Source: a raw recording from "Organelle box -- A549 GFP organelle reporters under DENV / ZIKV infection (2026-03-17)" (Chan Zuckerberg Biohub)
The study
Live A549 human lung adenocarcinoma cells, each well carrying one GFP-tagged organelle marker, were imaged in 3D every 6 h on a spinning-disk confocal in two uninfected wells, a Dengue-virus well and a Zika-virus well. The collection allows organelle and cell appearance to be compared with and without infection.

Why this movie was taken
It is one field of uninfected control well B3, one of 18 uninfected fields with this marker, to be set against the infected wells. Left: GFP-tagged ACTB, a marker for the actin cytoskeleton, as the archive's maximum projection, which may not span the full cell depth; gamma 0.7, fixed contrast, brightest parts can saturate. Right: label-free phase, one plane. 0.353 µm per pixel in the caption; fluorescence is reduced in size. Five frames, at 0, 6, 12, 18 and 24 h after the first frame; no virus was added to this well. Cells can move, divide or detach unseen between frames. No correction for bleaching, drift or focus. Fields of one well may overlap and are not independent replicates. The field was not chosen for what it shows and may be uneventful.

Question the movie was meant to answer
Without virus, do the ACTB signal, cell shape and cell coverage change over 24 h, and if so how?

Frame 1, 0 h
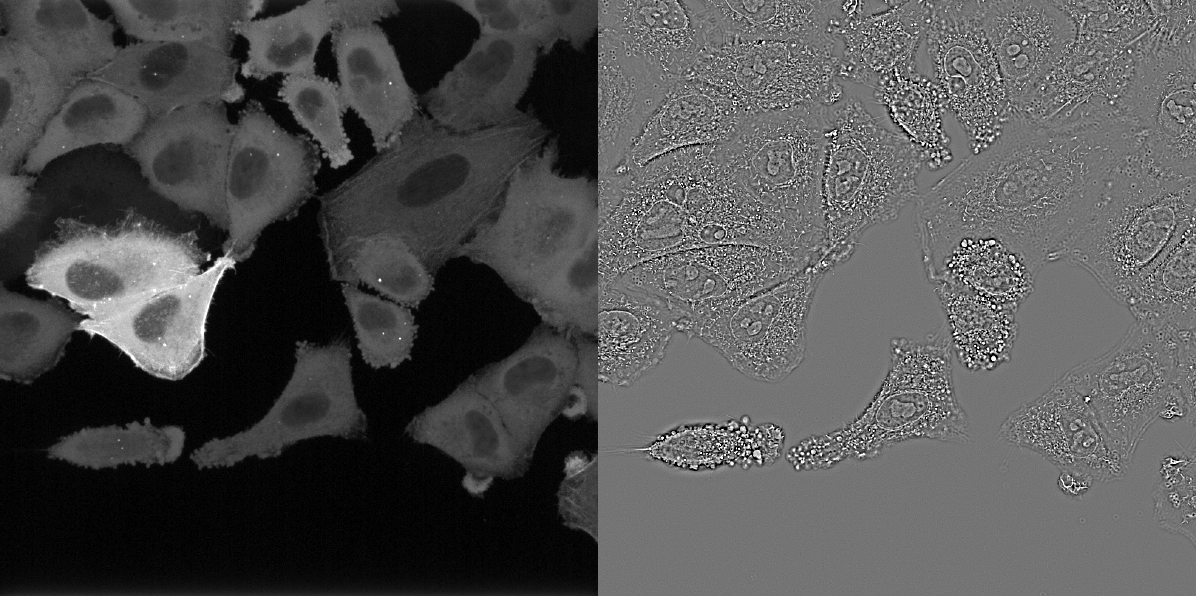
A549 cells, an epithelial line from lung adenocarcinoma, shape themselves and crawl with β-actin. Its monomers assemble into a cortex under the membrane, thin protrusions and contractile stress fibres, and they return to a soluble pool as filaments disassemble. GFP-ACTB reports both pools, so the haze filling each cytoplasm is probably largely unpolymerised actin, and the darker nuclei hold less of it. This uninfected well asks how much actin organisation, shape and coverage change over 24 h without virus, the baseline for judging infected wells.

The culture is now subconfluent: cells abut in a loose sheet on one side, with bare substrate and scattered cells on the other. Actin architecture differs between neighbours. A large, flat cell carries parallel stress fibres, while two adjoining bright cells have a strong cortex, with fine spikes fringing one of them. They may be sisters sharing a high tag level, since brightness here reflects expression as well as filament content. Phase reveals a cell body next to them that has almost no GFP signal, so dark areas are not necessarily empty. In the open space, an elongated cell has a blunt, lobed end and a thin tail opposite, suggesting polarised migration. Several narrower cells have knobbly, granular margins, perhaps blebbing or retracting; one frame cannot distinguish motility from stress.

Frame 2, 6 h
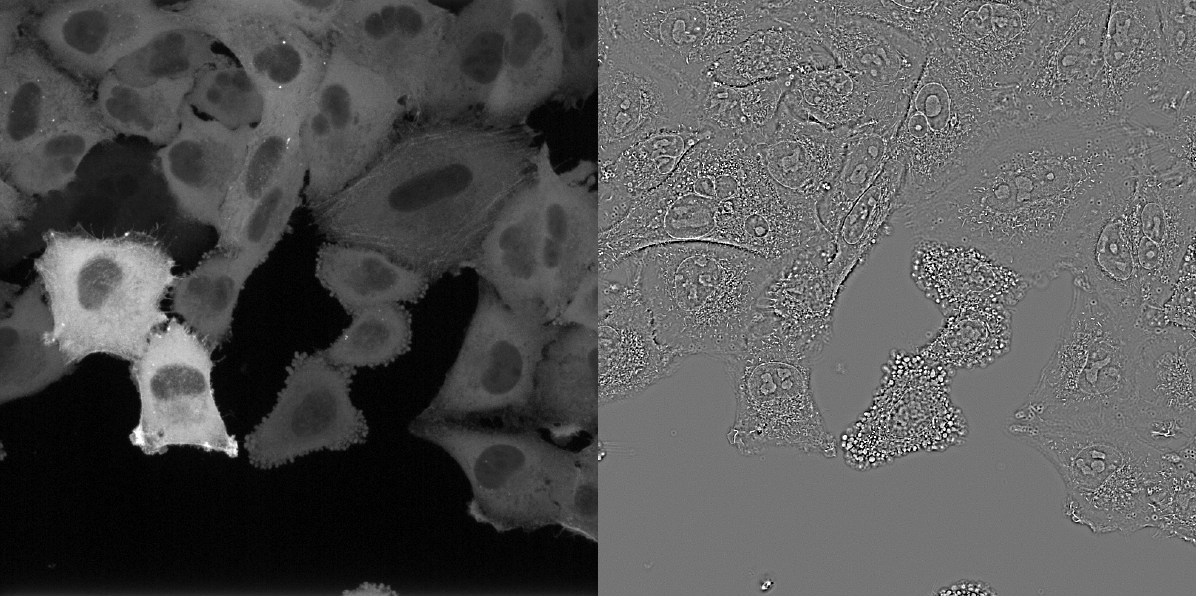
The cells are remodelling actin as they move and rearrange contacts, without any obvious field-wide change in GFP-ACTB. The two bright cells, probably the same pair, have exchanged their long shared border for a narrow junction as the lower one moved into bare substrate. Its free edge now bows inward between two actin-rich corners, as expected if adhesions hold the corners while contractile actin pulls the edge between them. The upper cell has lost much of its bright marginal cable and bears many fine spikes, either filopodia or retraction fibres; the haze in its cytoplasm suggests a more diffuse actin distribution.

The cell with a long arm in the gap has apparently drawn it in, becoming compact and knobbly beside two similar neighbours. These three remain attached, which argues against rapid death, though stress remains possible. The large flat cell keeps its stress fibres. The tailed cell has probably crawled out of view rather than detached: an overlapping field of the same well shows a similar elongated, knobbly cell still attached some 55 µm or more away. It lies on the side its tail pointed to, and fine fibres now trail from the opposite end, so it may have reversed its polarity. Meanwhile the sheet looks more crowded.

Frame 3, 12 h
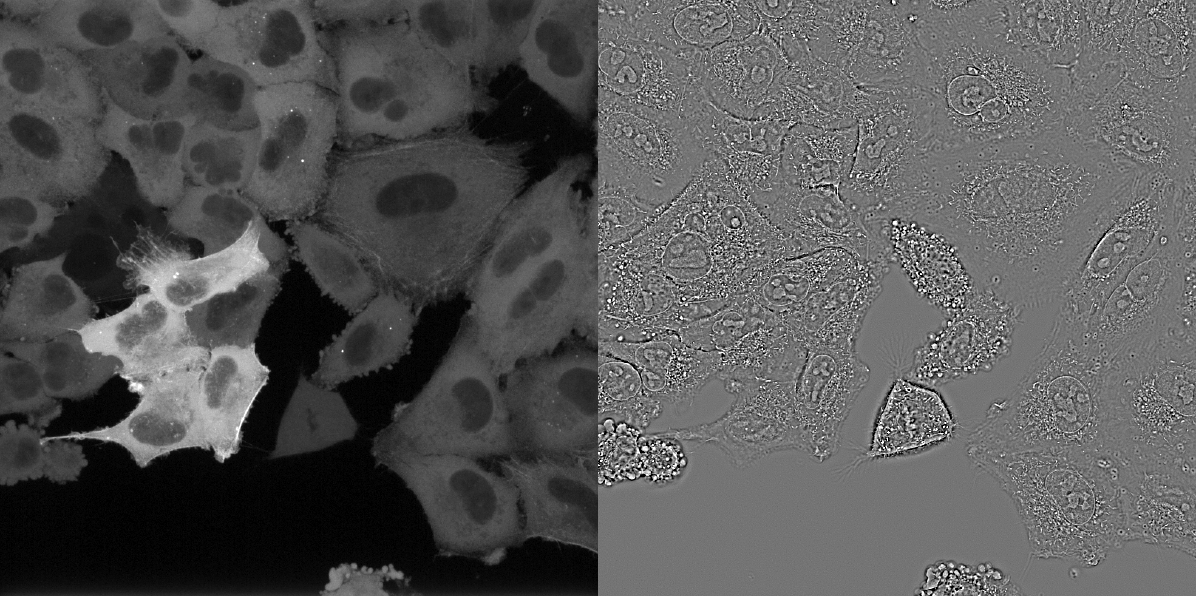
The bright lineage has probably divided: where two high-GFP-ACTB cells stood there are now four, each with one nucleus. Their summed GFP signal is almost unchanged from 6 h, as when two cells share out their actin, and an overlapping field showed no other bright cell close by on the sheet side at 6 h. Two divisions within one six-hour gap fit my guess that the pair were sisters, since sister cells can have closely matched cycle times (shown in a leukaemia line, PMC6303304) and daughters inherit the tag level, though mitosis itself was not caught. The four have already respread and polarised differently: the uppermost bears a fan of actin spikes over its dim neighbour, one lower cell trails a long thin process, and another has a thick actin cable along its free edge.

The lowest knobbly cell in the gap, if it is the same one, is now smooth-edged, with fine retraction fibres. Its nuclear shadow has given way to a narrow dark bar, probably a metaphase plate seen edge-on, so its earlier knobs need not have meant stress. The other two knobbly cells remain attached. Two adjoining, heavily blebbing cell bodies have appeared beside the bright lineage's trailing process; they could be the tailed cell returning or its daughters. The large flat cell keeps its stress fibres, and overall GFP-ACTB shows no clear shift.

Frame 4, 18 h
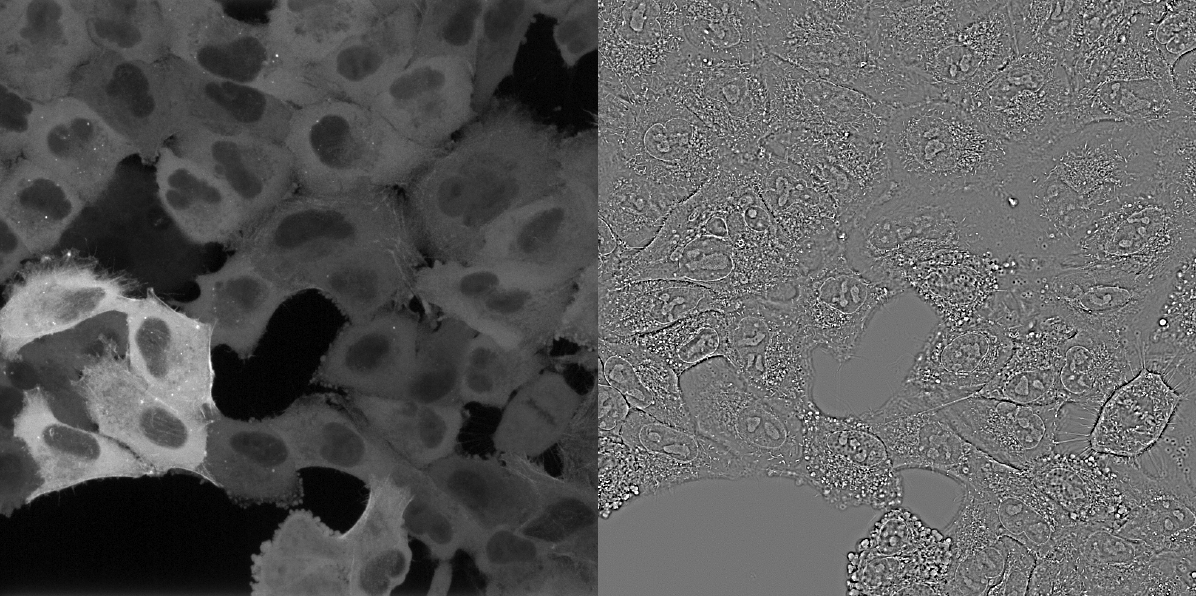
The sheet is closing over bare substrate, as cells on either side of the gap spread and make contact. What was a broad channel is now a few enclosed holes, although open substrate remains below the high-GFP-ACTB cells. Neighbours moved differently: the bright lineage shifted about 25 µm away from the gap while the almost unlabelled cell beside it shifted about 15 µm toward it. No single stage shift explains both, so the cells rearranged themselves. A dim, fibre-bearing cell now lining the hole may be the large flat cell, advanced into the gap.

The bright lineage still has four single-nucleus cells, supporting the earlier divisions. They now border dim cells on their inner side, while actin cables span their concave outer edges, probably under tension between adhesions; in other epithelial colonies, cables likewise form at concave fronts and pull cells forward (PMC10482382). Fine filaments cross the nuclear shadows, consistent with fibres above or below the nuclei.

The metaphase-like cell is no longer recognisable; two adjoining dim cells in the former gap may be its daughters. Another compact cell, fringed with retraction fibres, has no nuclear shadow but carries a narrow dark bar about 15 µm long, probably a second metaphase plate seen edge-on. One knobbly cell in the gap has apparently flattened and lost most of its knobs, so that state may be reversible. Blebbing persists in attached cells at the lower margin. General GFP-ACTB brightness shows no clear change.

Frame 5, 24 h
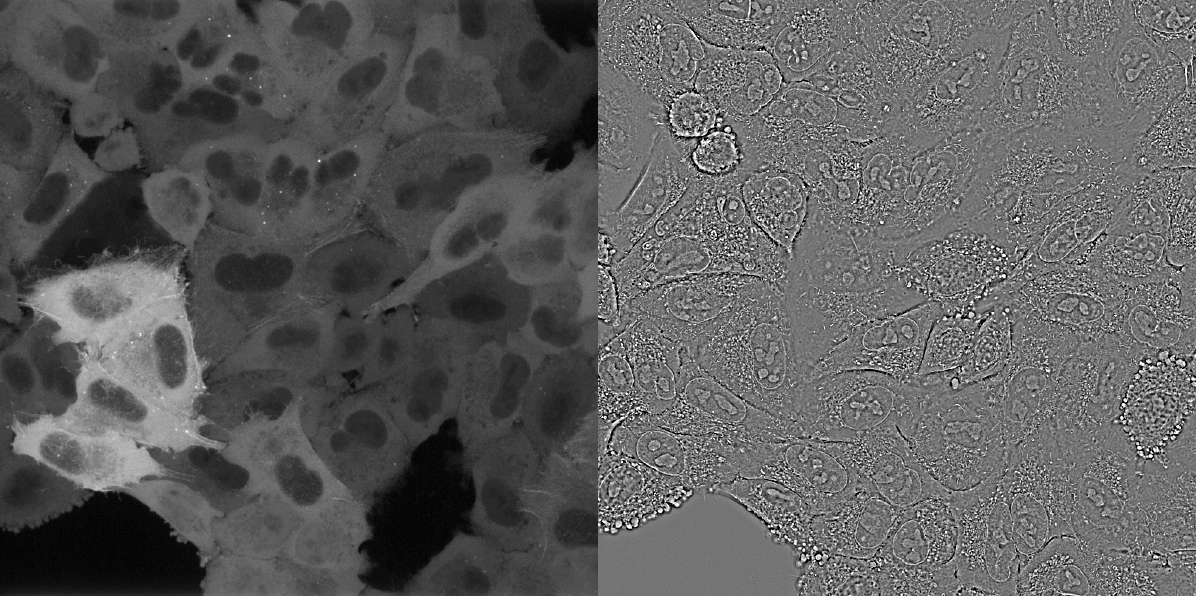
The sheet is now nearly confluent: cells have closed the central hole, and phase shows bare substrate mainly below the high-GFP-ACTB group. The dark area to the right of that group contains cell bodies in phase, so its cells carry little tag. Because the bright lineage has barely moved, stage drift cannot explain this closure; spreading, migration and division probably all contributed.

The four bright cells have drawn together, and dim neighbours now meet their outer side. Where a smooth actin cable bordered the hole, that edge now carries short spikes, and two cells extend narrow processes over or between neighbours. Contact has probably relieved the tension that held the free edge taut.

Two small, round, adjoining cells in the upper sheet are probably new daughters, though stress could also round cells. Knobbly cells persist, so this morphology occurs without virus. Over 24 h coverage rose and shapes changed repeatedly, while overall GFP-ACTB showed no clear trend.

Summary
A549 cells build β-actin into cortex, spikes and contractile bundles, and recycle it through a soluble pool. This lets them spread, pull and divide while keeping their contacts. At 0 h the culture was a loose sheet beside bare substrate, and a large flat cell carried parallel stress fibres, still visible at 12 h. By 6 h two high-GFP-ACTB cells had shortened their shared border, and one had moved outward with a concave free edge. By 12 h four such cells stood there with little change in their summed signal, most simply explained by two unseen divisions, and a cell in the gap carried a metaphase-like bar. By 18 h the gap had shrunk to small holes as cells spread and met, actin cables lined the bright cells' free edges, and a second cell carried a metaphase-like bar. By 24 h the sheet was nearly confluent. The bright cells had gained neighbours on their outer side and lost the smooth cable there, probably because contact changed edge tension. Two metaphase-like cells, at 12 and 18 h, and probable new daughters at 24 h suggest that proliferation helped migration and spreading fill the space.

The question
This movie answers the question partly. Coverage clearly rose: by phase texture, cells held about 66, 71, 80, 90 and 96% of the field at 0, 6, 12, 18 and 24 h. Cells crossing the field's edge make the exact gain uncertain; stage drift is not the main cause, since neighbours moved in different directions. Cell shapes changed in every interval as cells spread, retracted, divided and met neighbours, without one uniform direction. ACTB organisation changed locally, especially in the bright lineage (6, 12, 18 and 24 h). Overall GFP-ACTB brightness showed no trend: outside the bright lineage, the median level within labelled cells stayed within about 2%. The bright lineage's mean level fell by about a sixth while its area grew by more than half, as expected if its cells divided, spread and thinned. Fine changes could still be hidden by focus or projection. One field cannot establish the well's baseline; another field of this well overlaps it and is no independent replicate.

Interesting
Most nuclear shadows look simple and oval at 0 h, although phase already shows a nearly unlabelled cell with several nuclear outlines. Lobed or multiple shadows look commoner from 6 h onward, with clusters in the upper sheet at 24 h. This could reflect faulty mitosis, crowding or light stress. Fields from another uninfected well also contain such nuclei, some from the start. I am moderately sure of the shapes and less sure of the trend, since cells overlap in projection and enter the field. A DNA and membrane stain, with unimaged control wells, would test it.

Knobbly, granular margins occur in attached cells in every frame, so they are not specific to virus. They might mark weak adhesion, retraction or reversible stress: one such cell apparently went on to metaphase by 12 h and another flattened by 18 h. I am confident they occur, but unsure of their cause and of those identities. Imaging every few minutes with adhesion and death markers would show how often these cells recover.

Tag level varies strongly: a bright lineage stayed bright through its probable divisions, beside almost unlabelled cells and, at 24 h, cells no brighter than bare substrate. Heritable expression differences or a mixed population could explain this. I am confident of the variation, not its origin. Sorting, regrowth and genotyping would test it; masks from GFP alone would undercount coverage.

